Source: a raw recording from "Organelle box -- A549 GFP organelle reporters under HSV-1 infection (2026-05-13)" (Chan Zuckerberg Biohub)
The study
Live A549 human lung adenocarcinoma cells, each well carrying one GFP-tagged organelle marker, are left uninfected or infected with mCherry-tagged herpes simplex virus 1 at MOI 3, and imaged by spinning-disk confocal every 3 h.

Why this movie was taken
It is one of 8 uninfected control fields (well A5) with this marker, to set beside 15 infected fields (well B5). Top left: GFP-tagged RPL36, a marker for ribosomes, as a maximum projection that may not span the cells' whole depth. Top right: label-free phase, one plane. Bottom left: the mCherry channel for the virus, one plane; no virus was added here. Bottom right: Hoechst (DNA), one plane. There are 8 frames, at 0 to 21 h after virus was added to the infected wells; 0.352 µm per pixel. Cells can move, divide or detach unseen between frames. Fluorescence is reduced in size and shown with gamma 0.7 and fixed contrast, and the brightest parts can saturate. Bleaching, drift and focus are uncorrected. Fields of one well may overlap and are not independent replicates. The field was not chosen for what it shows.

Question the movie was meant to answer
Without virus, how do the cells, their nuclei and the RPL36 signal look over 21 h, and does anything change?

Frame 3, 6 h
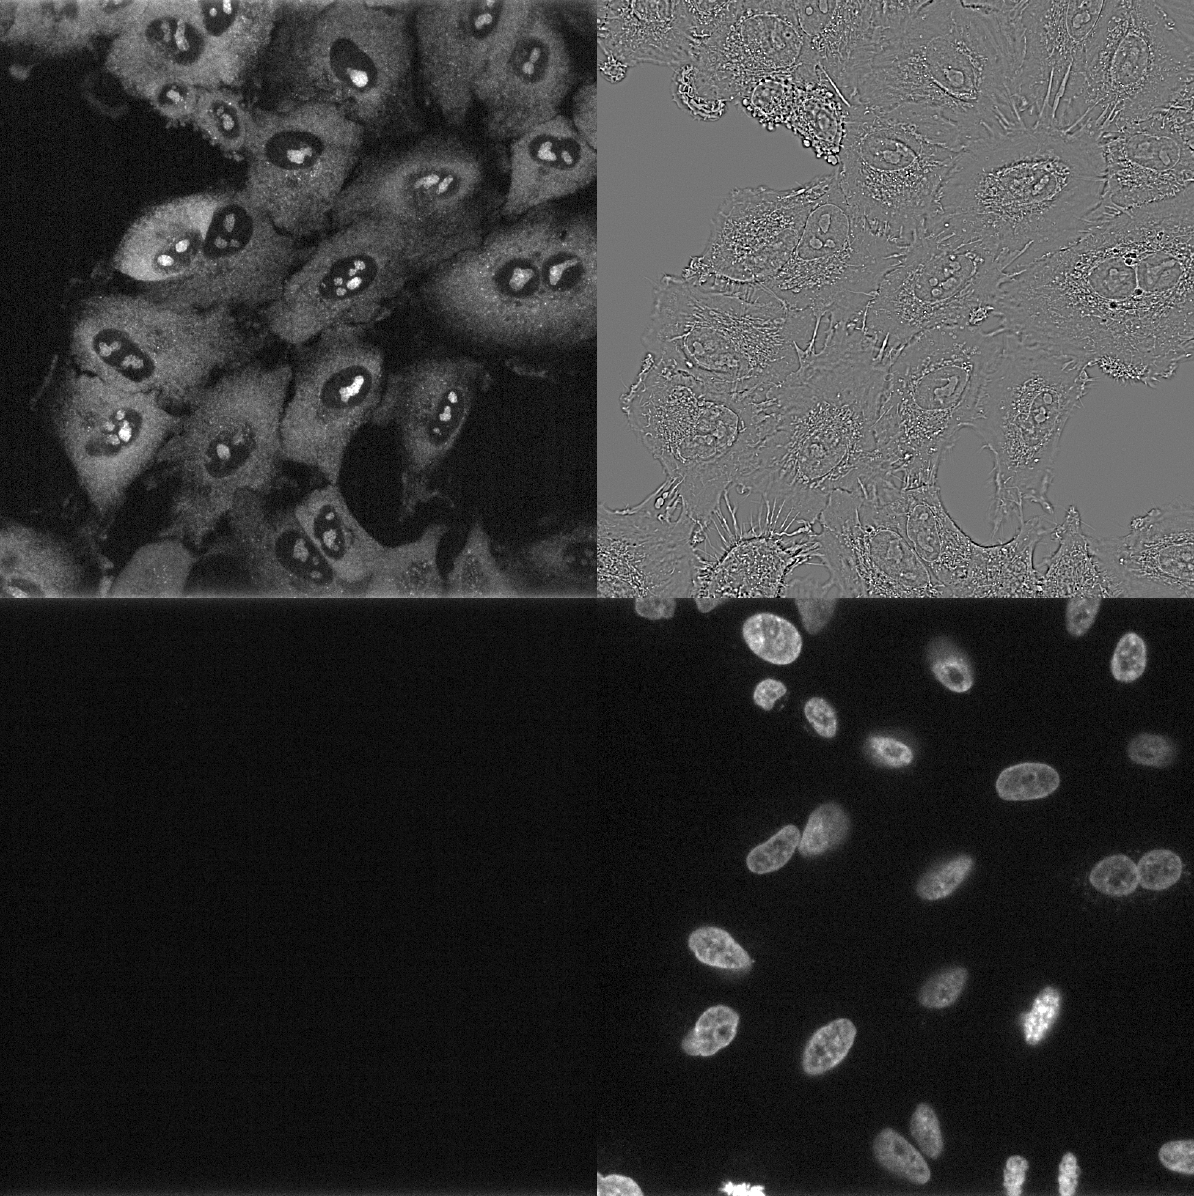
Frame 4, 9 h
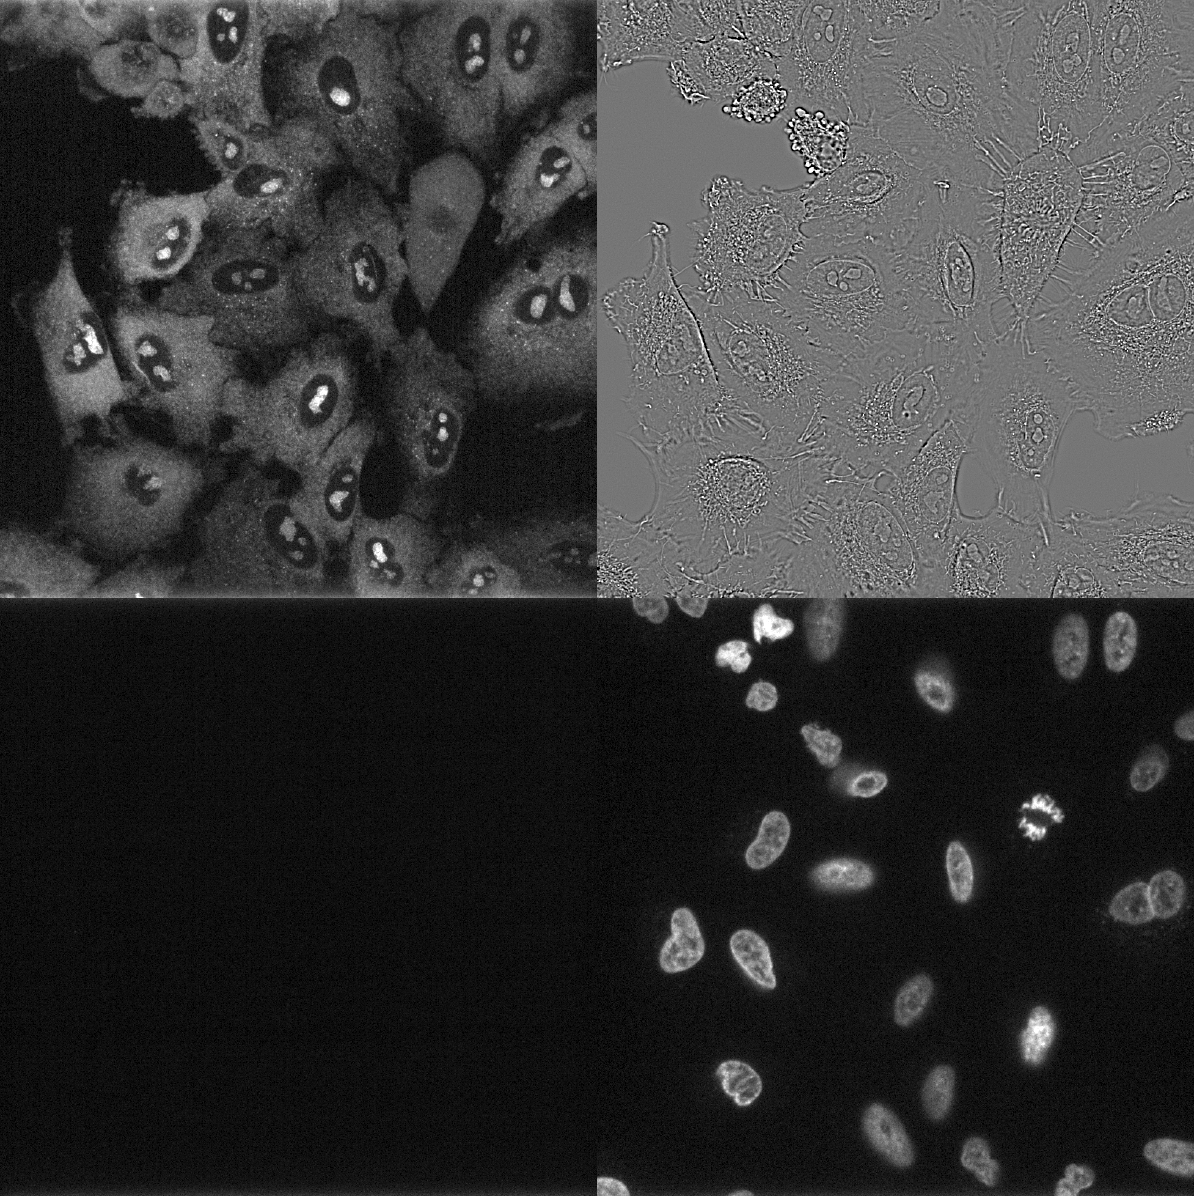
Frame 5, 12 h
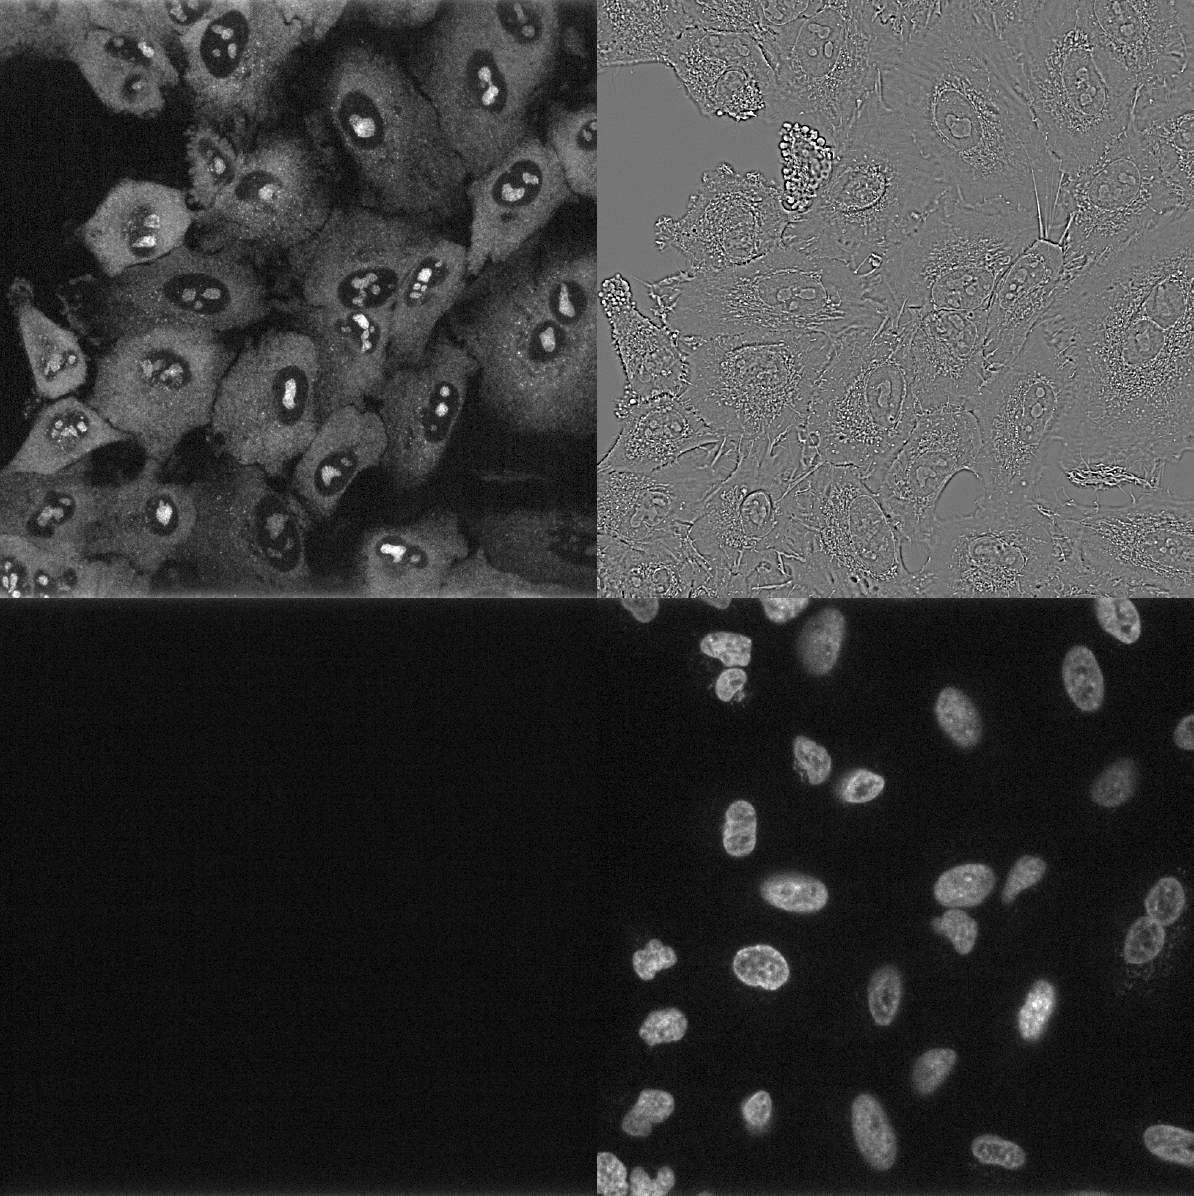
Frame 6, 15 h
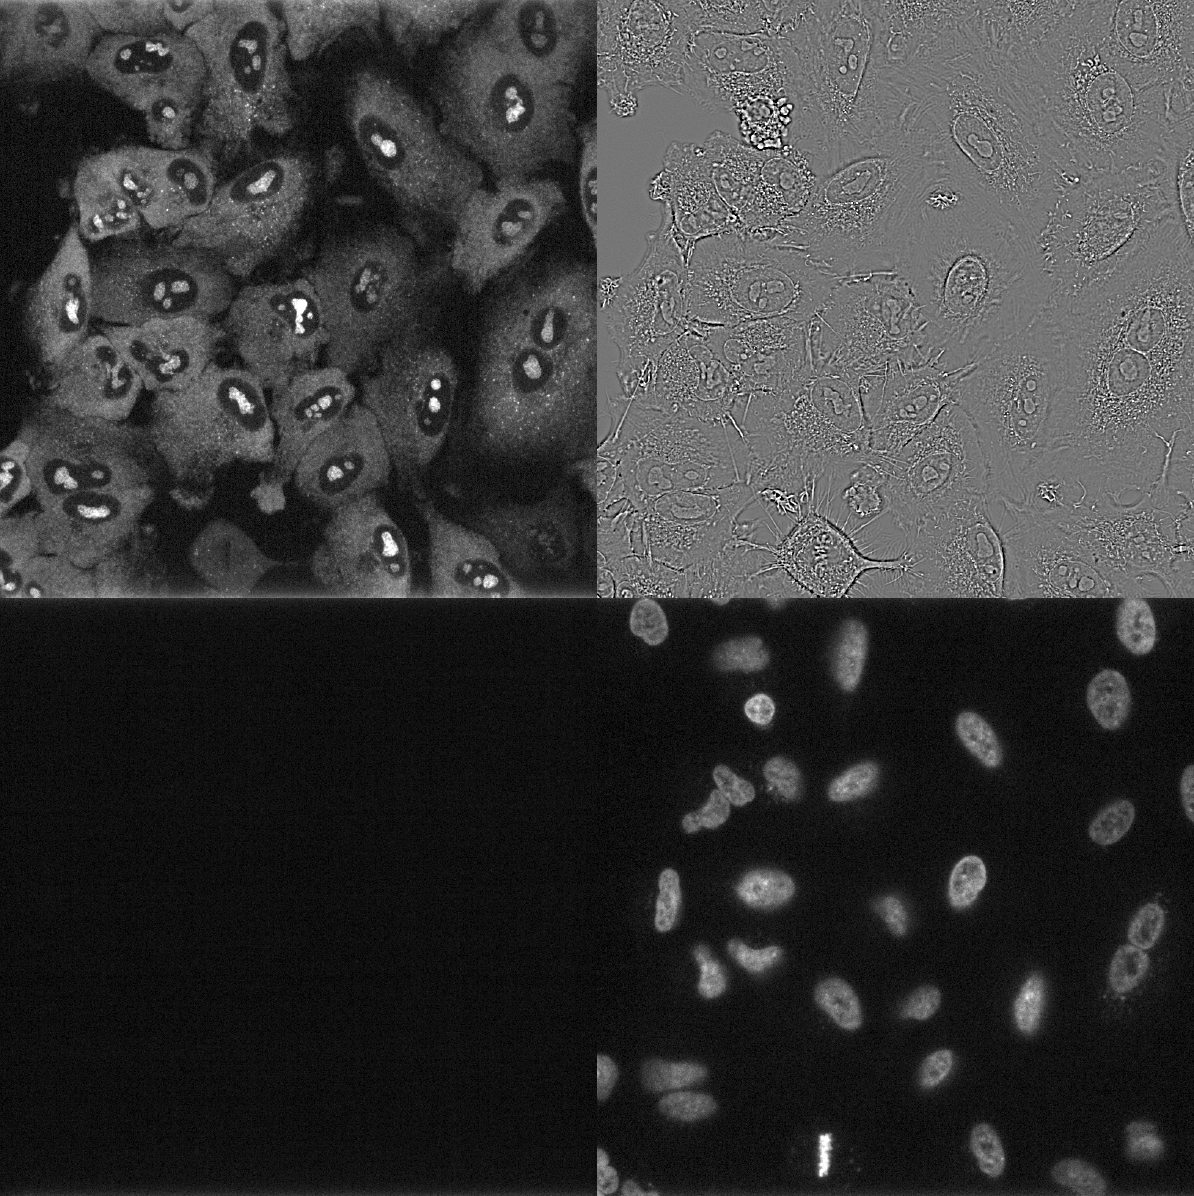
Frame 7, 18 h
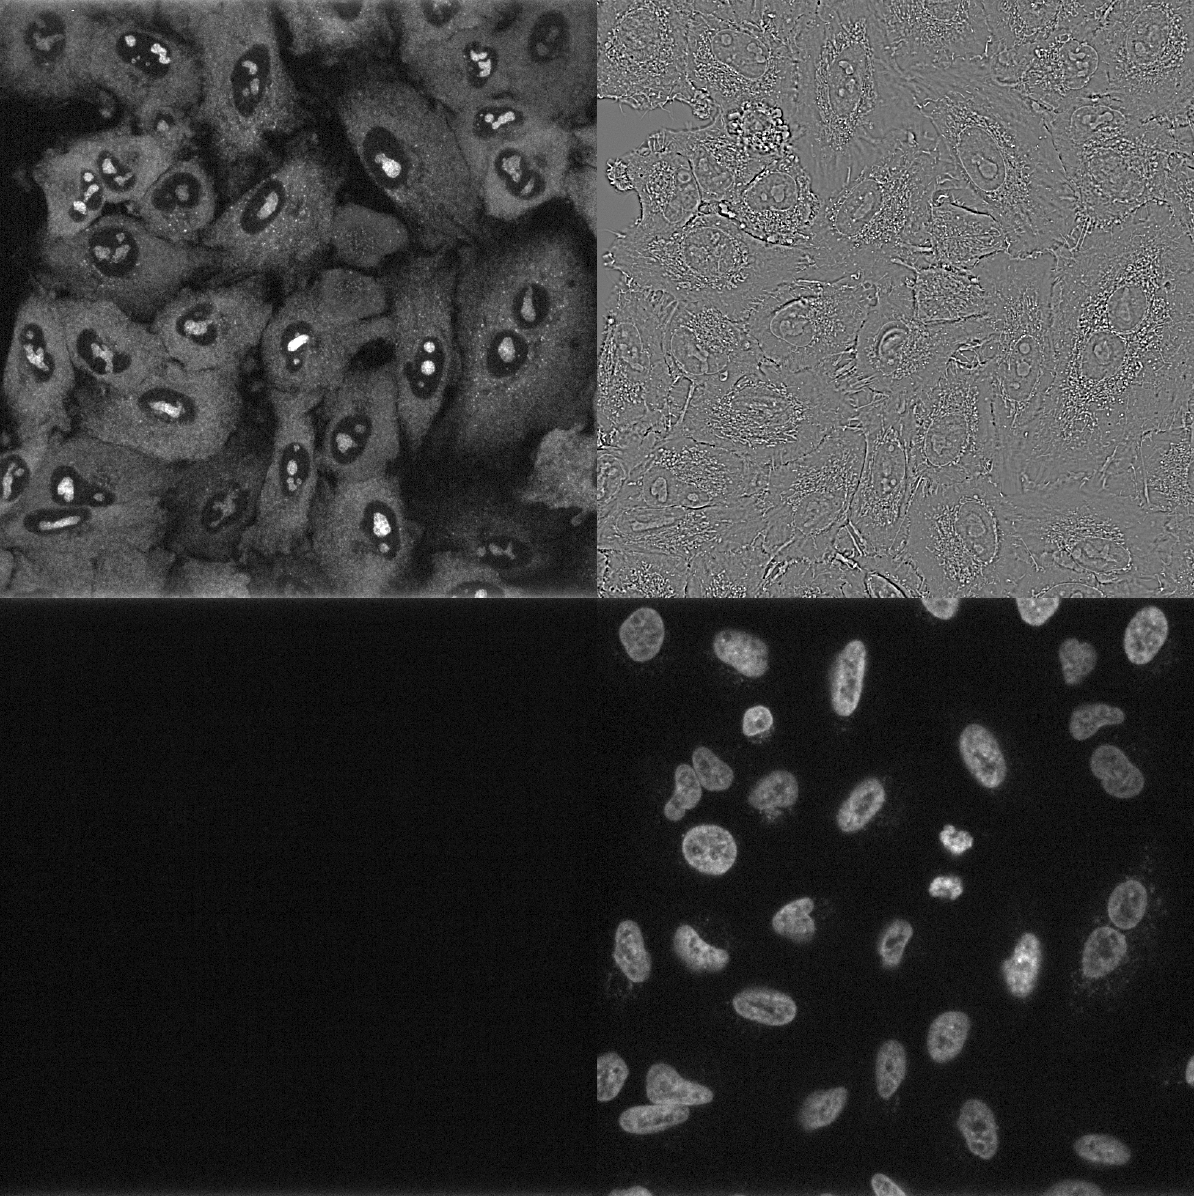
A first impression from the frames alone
Extranuclear Hoechst specks start in the binucleate cell and spread through the uninfected sheet. Seen: faint punctate Hoechst signal surrounds the apparent binucleate cell from 6 h and gets denser. By 18-21 h specks also flank many mononucleate cells, often on one side of the nucleus. My earlier measurement gave a rise from about 0.4 to 3.4 specks per nucleus in view, and two other uninfected fields of the well rose too. Known: Hoechst can collect in acidic organelles and can stain mitochondrial DNA, cytosolic chromatin or mycoplasma. Inference: the one-sided, juxtanuclear position fits lysosomes clustered near the centrosome. The early start in one large cell suggests that cell size, age or lysosome load sets the pace. This matters for the infected comparison, because extranuclear DNA-dye puncta could be misread as viral DNA or cGAS-relevant cytosolic DNA. Focus looks better after 3 h and could exaggerate the rise, but it does not easily explain the continued increase afterwards.

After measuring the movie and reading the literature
DNA-dye specks build up beside nuclei without virus
In uninfected lung cancer cells filmed for 21 hours, the share of nuclei with at least three faint DNA-dye spots beside them rose from 9 of 68 to 72 of 130 in four fields of one well; what the spots are, and how much comes from cells settling into the imaged plane, was not tested.

What the specks are cannot be tested here: there is no lysosome or mitochondrial marker, no dye-free well, no late-stained well and no Hoechst stack. What is seen is that uninfected cells show more faint DNA-dye specks beside the nucleus as the hours pass. Nuclei with at least three specks go from 9 of 68 at 0 h to 72 of 130 at 21 h in four fields of one well. Away from real specks, a mirror-image spot search finds at most 11 per frame, so noise does not make them.

The large cell with two touching nuclei leads the main field, with 12 specks at 6 h and 30 at 12 h while the rest of the field has few. This is one cell. In the other three uninfected fields the first cells are not consistently large, and nuclear area predicts little early on (rho 0.06). Nothing passes between cells.

The Hoechst image is one plane, not a projection. Could the plane make the rise? Sharper nuclei do show more specks, and counts dip when focus softens. At matched nuclear-edge sharpness the rise remains in 4 of 4 fields, though early groups are small (5-19 nucleus-frames). Edge sharpness does not tell how much cytoplasm lies in the plane, so a flattening, crowding sheet could still contribute, and perhaps suffice. The display (gamma, fixed contrast, reduced size) is the same at all times and would hide faint specks rather than create them.

The specks lie in granular cytoplasm, mostly to one side of the nucleus (0.69 against 0.38 by chance, 70 nuclei), and about a third coincide with a GFP punctum, twice chance. GFP is a projection, so that overlap is approximate. Hoechst signal at GFP puncta of fixed contrast rises clearly in two fields and not significantly in two, which weakens the case that existing granules load dye. Bleed-through is very unlikely, and red signal at specks is mostly camera pattern. I put endolysosomal granules gaining dye signal at about 50%, with plane change and mitochondrial DNA as the main rivals.

Two infected fields show specks sooner, also at matched sharpness (0.66 of 41 against 0.26 of 46 nucleus-frames at 6-9 h), but that is one well against one, with different cell shapes. The practical caution is modest: in these fields, extranuclear Hoechst dots are not by themselves evidence of viral DNA.

The record does not mention this. The nearest paper opened notes small DNA-dye puncta in overexposed mock-infected fibroblasts; only the live time course in A549 is added here.

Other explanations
1. Plane or flattening change only: about 22%. For: single fixed Hoechst plane, sheet fills over time, dips with softer focus, flat-looking peers have more specks early (4.9 vs about 2.2 for matched-sharpness nuclei). Against: rise at matched sharpness in 4 of 4 fields. Edge sharpness does not report how much cytoplasm is in the plane, so this is not excluded.
2. Mitochondrial nucleoids slowly stained: about 16%. For: small puncta in granular cytoplasm, seen around a metaphase plate; live DNA dyes do stain nucleoids. Against: one-sided clusters, GFP overlap, few per cell (though most could be below detection).
3. Autofluorescent lysosomes, lipofuscin or photoproducts alone: about 9%. For: GFP overlap; red slightly raised at specks; one A5_4 frame (12 h) has Hoechst-red correlation 0.217. Against: otherwise Hoechst-red correlation in cytoplasm (0.06-0.09) is close to that in cell-poor background and between mismatched frames, so mostly fixed camera pattern. No dye-free well.
4. Mycoplasma, debris or nuclear fragments: about 3%. Against: perinuclear, one-sided, almost none far from cells (one A5_4 frame had 9).
5. Bleed-through: very unlikely. GFP-bright nucleoli are dark in Hoechst and Hoechst-bright nucleoplasm is dark in GFP.

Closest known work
Nearest opened: PMC13506004 (passages). HSV-1 drives nuclear DNA blebs into fibroblast cytoplasm by 1 h; PicoGreen in fixed cells; overexposed mock cells also show small puncta, some inside mitochondria. Same: DNA-dye dots in uninfected cytoplasm. Left as new: only the time course of Hoechst specks in live uninfected A549 cells.
PMC6143240 (opened at passages): DAPI, SYBR and PicoGreen have been used for live nucleoids; Hoechst is only a nuclear counterstain. Supports rival 2 in kind.
PMC5595809 (opened at passages): SYBR Green I nucleoids live in HeLa; different dye.
PMC4246133 (opened at passages): acid or UV gives green-emitting Hoechst 33258; does not show lysosomes.
PMC11468280, PMC10906819 (opened at passages): long-term live Hoechst 33342 for counting nuclei; the keyword passages do not report specks.
PMC6952905 (opened at passages): mycoplasma and Hoechst/DAPI; the distribution here does not fit.
PMC7674423, PMC10420284 (not opened; listings only): Hoechst is a protonatable base that associates with membranes. PMC8609356 (not opened): HSV-1 releases mtDNA; infected wells only.

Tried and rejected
Hoechst-red overlap looked like autofluorescence until cell-poor and mismatched-frame controls gave nearly the same correlation. Large or binucleate cells first, as a rule: not supported. Mean ring intensity around nuclei did not rise (0.0276 at 0 and 21 h); nuclear blur dominates it, but it does not support the claim. The unmatched test of Hoechst at all GFP puncta rose in 4 of 4 fields, but with fixed puncta contrast only 2 of 4 are clear. Infected GFP-Hoechst correlation not used, because GFP is reorganised by infection. The first reader's 0.4 to 3.4 per nucleus was not reproduced exactly (0.56 to 4.35). An earlier draft of this report gave 33-46% for the phase contrast; the a check values are 24-31%. One script crashed on late frames and was rerun.

